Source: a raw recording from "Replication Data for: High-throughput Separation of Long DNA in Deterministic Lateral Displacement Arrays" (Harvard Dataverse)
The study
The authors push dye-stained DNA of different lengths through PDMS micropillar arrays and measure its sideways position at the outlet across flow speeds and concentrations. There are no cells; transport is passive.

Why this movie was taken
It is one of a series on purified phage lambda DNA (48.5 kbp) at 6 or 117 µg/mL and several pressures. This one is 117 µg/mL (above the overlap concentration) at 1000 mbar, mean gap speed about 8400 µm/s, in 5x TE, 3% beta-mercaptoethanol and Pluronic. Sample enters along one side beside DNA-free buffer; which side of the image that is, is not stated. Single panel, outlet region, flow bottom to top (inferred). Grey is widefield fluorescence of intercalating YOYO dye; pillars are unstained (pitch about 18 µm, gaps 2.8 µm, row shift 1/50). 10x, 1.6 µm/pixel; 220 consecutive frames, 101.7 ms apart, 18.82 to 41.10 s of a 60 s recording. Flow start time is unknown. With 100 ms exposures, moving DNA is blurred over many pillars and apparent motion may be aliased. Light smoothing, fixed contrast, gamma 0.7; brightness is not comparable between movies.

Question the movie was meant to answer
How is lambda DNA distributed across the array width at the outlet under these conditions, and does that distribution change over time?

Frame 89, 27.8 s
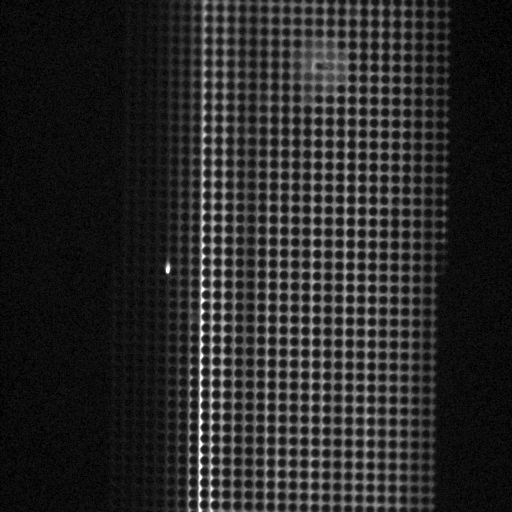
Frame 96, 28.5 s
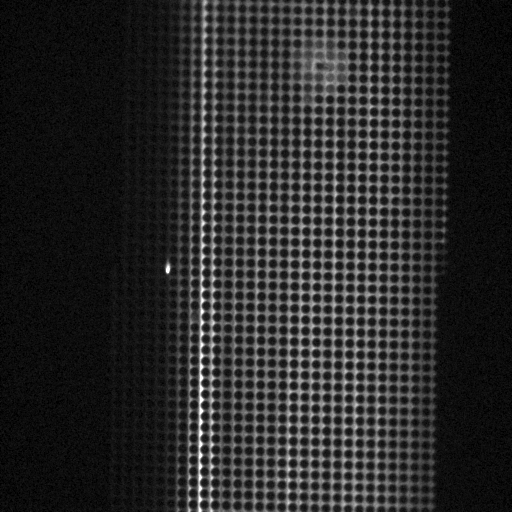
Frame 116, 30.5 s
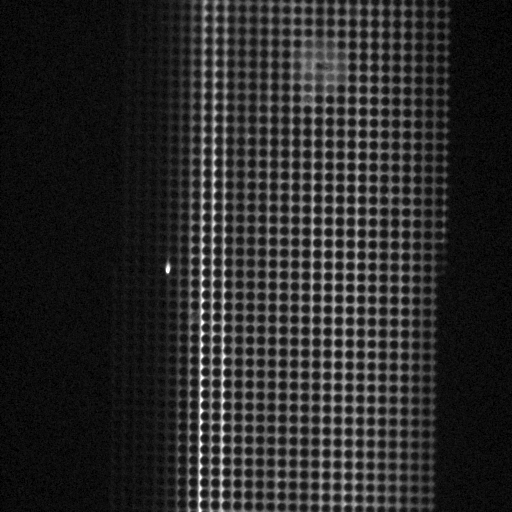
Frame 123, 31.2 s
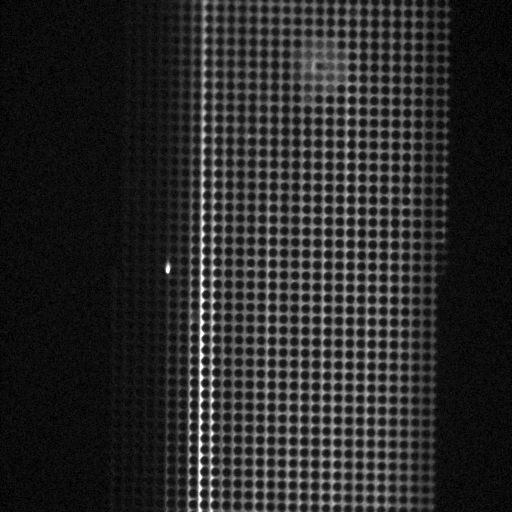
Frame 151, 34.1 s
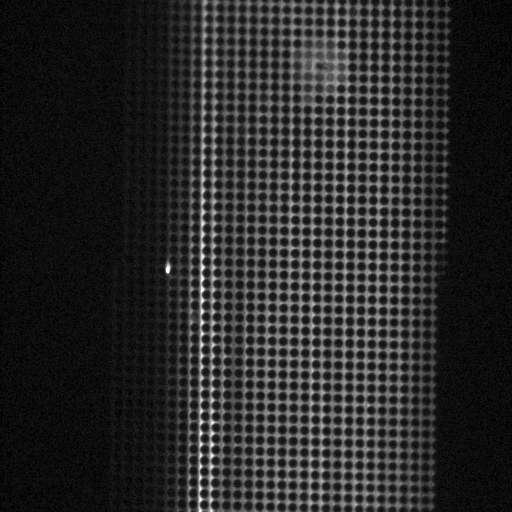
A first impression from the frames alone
A rich third lane is paired with DNA-poor lanes two to three lanes further inside. Seen in frames: the third lane is loaded while the fifth lane (27.7-27.8 s, 36.4 s), the fifth to seventh (38.3 s) or a strip centred on the sixth (39.0-39.2 s, with a rich second lane) is depleted. The poor stretch then travels out with the flow. The notes report r about -0.45, at the same moment or 0.1-0.2 s later, in both halves of the movie. Inference: a fixed sideways spacing between gain and loss is not the simplest result of random feed noise. It could come from crowded, stretched coils being gathered upstream, or from a lane-scale elastic modulation whose sideways wavelength is a few pitches. Established: more concentrated lambda DNA in quadratic pillar arrays forms elastic waves (PMC10893274, cited in the notes). A lane-locked relative in a tilted array near overlap would be worth documenting. The pairing already exists on entry to this field, so its origin is unseen.

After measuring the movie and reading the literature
Bursts in one DNA lane, dimmer lanes inside
In one recording of crowded DNA pushed fast through a pillar array, 14 of 17 bright bursts in one lane near the stream's edge came with a small dimming, about 4% on average, of the lanes two and three places deeper; no other lane of 21 tested showed this, and the cause lies upstream, out of view.

What could not be tested comes first. There is no inlet or upstream view and no second movie at this concentration and speed, so neither origin nor repetition can be judged. The 6 ug/mL control shows anticorrelations of similar size, though slow and near their null.

Crowded lambda DNA driven fast through this tilted array leaves in parallel lanes. The third lane of the bright edge band flickers strongly (CV 21%). In 14 of 17 of its bursts the lanes two and three places deeper were below their mean (7 of 9 in the first half, 7 of 8 in the second), against a base rate of 44%; none of 204 time shifts did as well. The mean deficit is only 4.4%. Conversely, 7 of 8 deep depletions came with a rich third lane. So bursts and deficits do go together in this movie, with exceptions at frames 25, 76, 153, 182 and, by other measures, 35, 152 and 206.

As a continuous correlation it is weaker: -0.34 at once and -0.40 a tenth of a second later, but -0.58, -0.45, -0.12 and -0.24 by quarter. Searched over all lanes at this spacing p is 0.02, in the second half alone 0.86, and over all pairs 0.10. The fourth lane is not depleted and the seventh hardly, so the first reader's list of lanes is too wide.

Only 1 of 21 source lanes shows the pattern. A wave with a set sideways wavelength should repeat at other lanes and reverse in the troughs; it does neither. That argues against the wave reading.

The disturbances cross the view in about one frame and are paired from the lowest edge. They were made upstream. Some redistribution between lanes is likely, as lanes 12-14 lose about a quarter of the gain. I first favoured withheld leakage: a lane that keeps more DNA feeds less to deeper lanes. The adjacent lane speaks against it, since it follows bursts positively two frames later. A defect upstream would explain why one lane is singled out, but is unseen. Mechanism stays open.

The same solution at 10-20 mbar shows no lane flicker above 0.3%, so fast flow, or something accompanying it, matters. Blur, glare and averaging would not make a negative pairing; the excerpt, 22 of 60 s, could misstate its strength.

The source paper, the nearest I opened, reports the extra outlet peak for this sample at 8.4 mm/s and viscoelastic stream instabilities for T4 DNA. Published DNA waves occur in untilted, more concentrated systems. What is left as new is a small lane-level pairing in one movie.

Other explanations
1. Chance pick among many lane pairs (about 0.15). For: all-pairs p = 0.10; second-half search p = 0.86; a nine-lane pair is as strong. Against: 14/17 bursts with 0 of 204 shifts as good, 7/8 in the second half; p = 0.02 searched at this spacing. The event test was made after the pair was chosen, so it is not corrected for that choice.
2. Lane-scale elastic wave with a sideways wavelength of a few pitches (about 0.1). For: published waves in crowded lambda DNA; the deficit trails by 0-0.1 s. Against: 1 of 21 lanes; mean r at separations 2-3 is +0.07 raw, -0.02 detrended; no mirror response to troughs.
3. Upstream deposit or pillar defect switching DNA between lanes (about 0.2, overlaps with the best explanation). For: one fixed lane. Against: nothing upstream imaged; the visible bright spot lies on the faint flank.
4. Optical, display, codec or averaging artefact (about 0.03). Blur and glare give positive coupling; clipping 0.05%; unlinearised centre-pixel signal gives -0.37.

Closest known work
Nearest: PMC9611613 (opened), the source: same device, same extra peak, stream instabilities shown for T4 DNA. Left as new: only the lane-resolved pairing of bursts in one lane with a small deficit two and three lanes deeper, for lambda DNA, in one movie. PMC10893274 (opened, passages): lambda DNA at 400 ug/mL (C/C* about 4) in a quadratic array gives regular travelling waves, wavelengths within about 300 um along and 150 um across the flow; hexagonal arrays show depletion zones with fixed local bias. Same: rich and poor regions of crowded lambda DNA among pillars. Differs: untilted, more concentrated, many pillars wide, not one lane. PMC10603618 (opened, passages): waves in arrays of asymmetric pillars; says waves were met during DLD work and can raise or lower separation. PMC5827740 (search result, not opened): viscoelastic fluids shift the DLD critical size.

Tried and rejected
- Lower, upper and nine separate height bands: all agree.
- Common-mode and drift removal: effect persists; strong negatives for source lanes 19 and beyond there are self-subtraction and were ignored.
- General sideways spacing: absent.
- Trough-triggered averages: no mirror image.
- Within-field transfer: the change of lanes 11 and 12 along the view correlates with lane 10 at +0.22 (p = 0.005) and +0.21; lane 12's value is confounded by regression to the mean, so not used.
- Retained-DNA leakage as the sole cause: weakened by lane 11's positive delayed response.
- Injection controls: 1% pairing recovered in the low-speed movies; in this movie only at about 6-15%, because lane noise is about 5%.
- The -0.7 values at 6 ug/mL, 100 mbar come from slow drift near their null.
- Projection, averaging or excerpt: 100 ms exposures average each lane over many pillars, so short-scale structure and true lags below 0.1 s are lost, but averaging cannot make a negative pairing. Results hold in single bands and in centre-pixel unlinearised data. The excerpt covers 22 of 60 s and the effect is uneven within it, so its average strength could be a matter of which stretch was kept.

